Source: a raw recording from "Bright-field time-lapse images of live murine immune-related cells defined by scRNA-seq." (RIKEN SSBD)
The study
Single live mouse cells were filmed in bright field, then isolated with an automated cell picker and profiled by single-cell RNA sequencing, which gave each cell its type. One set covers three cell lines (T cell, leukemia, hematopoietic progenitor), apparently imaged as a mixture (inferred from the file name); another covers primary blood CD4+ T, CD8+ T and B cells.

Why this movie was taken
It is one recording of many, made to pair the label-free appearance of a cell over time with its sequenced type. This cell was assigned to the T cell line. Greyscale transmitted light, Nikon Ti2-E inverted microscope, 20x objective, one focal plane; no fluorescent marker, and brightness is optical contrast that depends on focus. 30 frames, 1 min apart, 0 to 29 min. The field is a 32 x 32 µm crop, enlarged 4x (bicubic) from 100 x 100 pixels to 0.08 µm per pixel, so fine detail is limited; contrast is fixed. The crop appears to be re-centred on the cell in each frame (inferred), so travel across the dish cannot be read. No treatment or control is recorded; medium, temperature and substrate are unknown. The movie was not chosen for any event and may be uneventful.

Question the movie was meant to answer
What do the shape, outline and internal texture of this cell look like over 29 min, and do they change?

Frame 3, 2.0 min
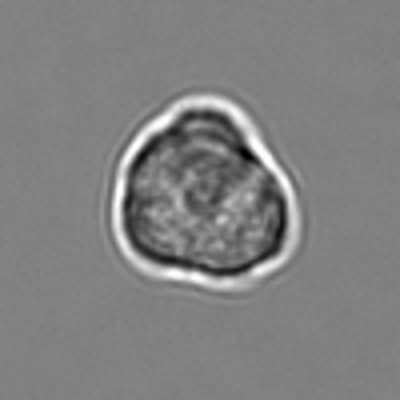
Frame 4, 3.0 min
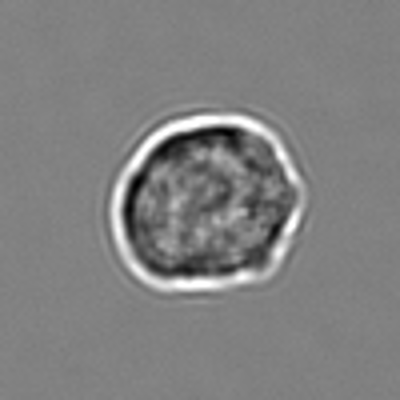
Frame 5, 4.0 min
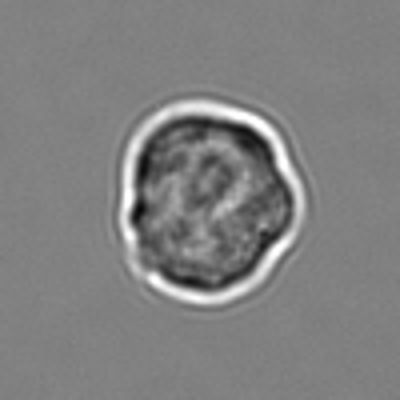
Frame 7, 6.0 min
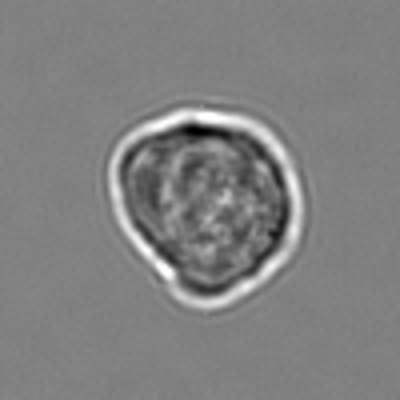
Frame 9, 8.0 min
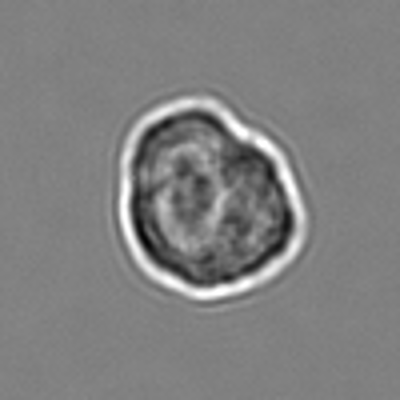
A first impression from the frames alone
Protrusion sites may advance around the cell in one rotational sense, like slow circus movement. The notes treat the sites as shifting without order. In several runs their order looks directional. The cap at 2 min is followed by a point about a quarter turn away at 3 min, a bulge there at 4-5 min, and a cap roughly half a turn from the first at 6-7 min. In the same sense, the lobe at 12 min is followed by a corner further round at 13-14 min, and the lobe at 17 min by the lifted membrane at 18-19 min. The large bleb at 24 min is followed by a small bleb at 26 min, a basal point at 27 min and a thin flank at 28 min. Blebs and lobes that travel round the perimeter (circus movement) are known in other rounded cells, but usually run faster. A travelling zone of weak cortex or contractility could do this. The pale-rimmed area swings back and forth rather than turning steadily, so simple rotation of the whole cell does not explain the order. Against it, several frames show more than one site, the sites at 8-11 and 22 min do not fit neatly, and one frame per minute can alias speed and direction.

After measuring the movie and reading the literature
No sign that T cell bulges circle round
This one T cell keeps pushing out small bulges at changing places on its edge, and measurement found no sign that they move around the cell in one direction, although brief or very fast circling could not be ruled out at one picture per minute.

The first reader proposed that protrusions on this mouse T-line cell travel round its edge in one sense, like slow circus movement. The decisive test, fast filming with cortex reporters, cannot be run, and at one frame per minute brief or fast travel may be missed. Within those limits the claim fails in the one cell for which it was made.

The shapes are real: the cap at 2 min, the corner at 13-14 min, the lifted edge at 18-19 min and the lobe at 24 min are plain by eye, in a cell of steady area. If sites travelled, each outline should match the next after a turn in one sense. At one minute the preference for either sense was no larger than in shuffled frames (radius p = 0.84, curvature 0.40, rim 0.76). The most protruding site took 14 clockwise and 14 counter-clockwise steps. In the reader's own four runs, 7 of 13 steps leaned counter-clockwise and 6 clockwise (p = 0.90). Against this, radius at two minutes leaned clockwise (p = 0.03-0.06), but over all 18 tests that is expected by chance (p = 0.42), and most steps in the 24-28 min run were clockwise.

Apparent order is easy to find because there are about three sites per frame. Shuffled frames give a median longest chain of 14 frames; the movie gives 9 clockwise and 13 counter-clockwise. Supposed successive positions coexist at 4 and 5 min, the right-hand site moves the other way from 14 to 16 min, and the 25 min corner, left out of the run, is counter-clockwise of the bleb before it.

The broad outline stays alike for one minute but not two (0.28, then -0.03). This is mostly overall shape: finer features hardly persist (0.05, p = 0.096), so I do not claim that individual bulges stay put. That the caps are blebs, and that they start at random, is inferred.

The method finds a continuous 1 µm bump circling at 45-90° per minute in 89-95% of trials, but four short runs in only 24-56%, rising to 83-99% at 1.5 µm. Re-centring cannot rotate the image, and correcting for interior rotation gives p = 0.83. None of the five other movies shows consistent direction, though only four could be measured and a few isolated nominal values appeared.

The record has no paper and none was found. The nearest opened result is T-cell blebbing after Arp3 knockdown (PMC7028084). Nothing new remains.

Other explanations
(a) Intermittent or weak circus movement: about 10%. For: nominal lag-2 sign, CW lean in 3 of 4 steps of the 24-28 min run, power only 24-56% at 1 µm even when runs are known. Against: all four runs together p = 0.90; family-wise p = 0.42.
(b) Fast circus movement aliased at 1 min: about 7%. For: near or above 180°/min the sense is unreadable. Against: broad outline correlated at zero shift over one minute, which is weak evidence because fine features are not.
(c) Whole-cell rotation carrying the sites: about 5%. For: confident interior matches turn -12 to +28° per frame. Against: both senses occur, and after cumulative derotation asymmetry is -0.78, p = 0.83 against its own shuffled null.
(d) Segmentation, focus or crop artefact as the main source: about 3%. Per-frame re-centring shifts but does not rotate the image, and radii were measured from each frame's own centroid; background is steady (128.9 to 127.6). The contour does carry small nicks at the halo fringe. Frames were not averaged or dropped; 4x enlargement smooths detail but cannot create an order. One-minute sampling and the choice of frames by the reader could create the apparent order.

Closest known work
Nearest opened: PMC7028084 (passages read), blebbing of primary T cells after Arp3 knockdown, with transient balloon-like protrusions at the leading edge. Same: bleb-like protrusions of T cells. Differs: perturbed, migrating cells; the passages read do not report circulation. Nothing is left as new here.
PMC7725310 (abstract passage read): start of a first pseudopod is a random event, and an extending one inhibits a second. Same: stochastic initiation. Differs: pseudopods of other amoeboid cells, and here several sites coexist.
Opened by word search with no match for circus or travel: PMC9337749, PMC5532237, PMC4807848; PMC4632591 for 'circus' and 'around the cell'. Circus movement itself is background knowledge; searches returned no paper on it.

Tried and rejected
First outline by absolute contrast followed the outer halo and was replaced (a check stopped on another movie). Three signals, three lags, four single-site rules, site chains with three step windows, three smoothing widths (p = 0.78-0.84), angular-mode bands (main, lag 1, p = 0.73, 0.86, 0.13; lag 2, p = 0.08, 0.11, 0.45) and derotation (p = 0.83) showed no directed travel in this cell. My earlier claim that individual protrusions stay in place for about a minute was narrowed to the broad outline after a check. The other6 site rules, cut off in a check, were rerun in a check.

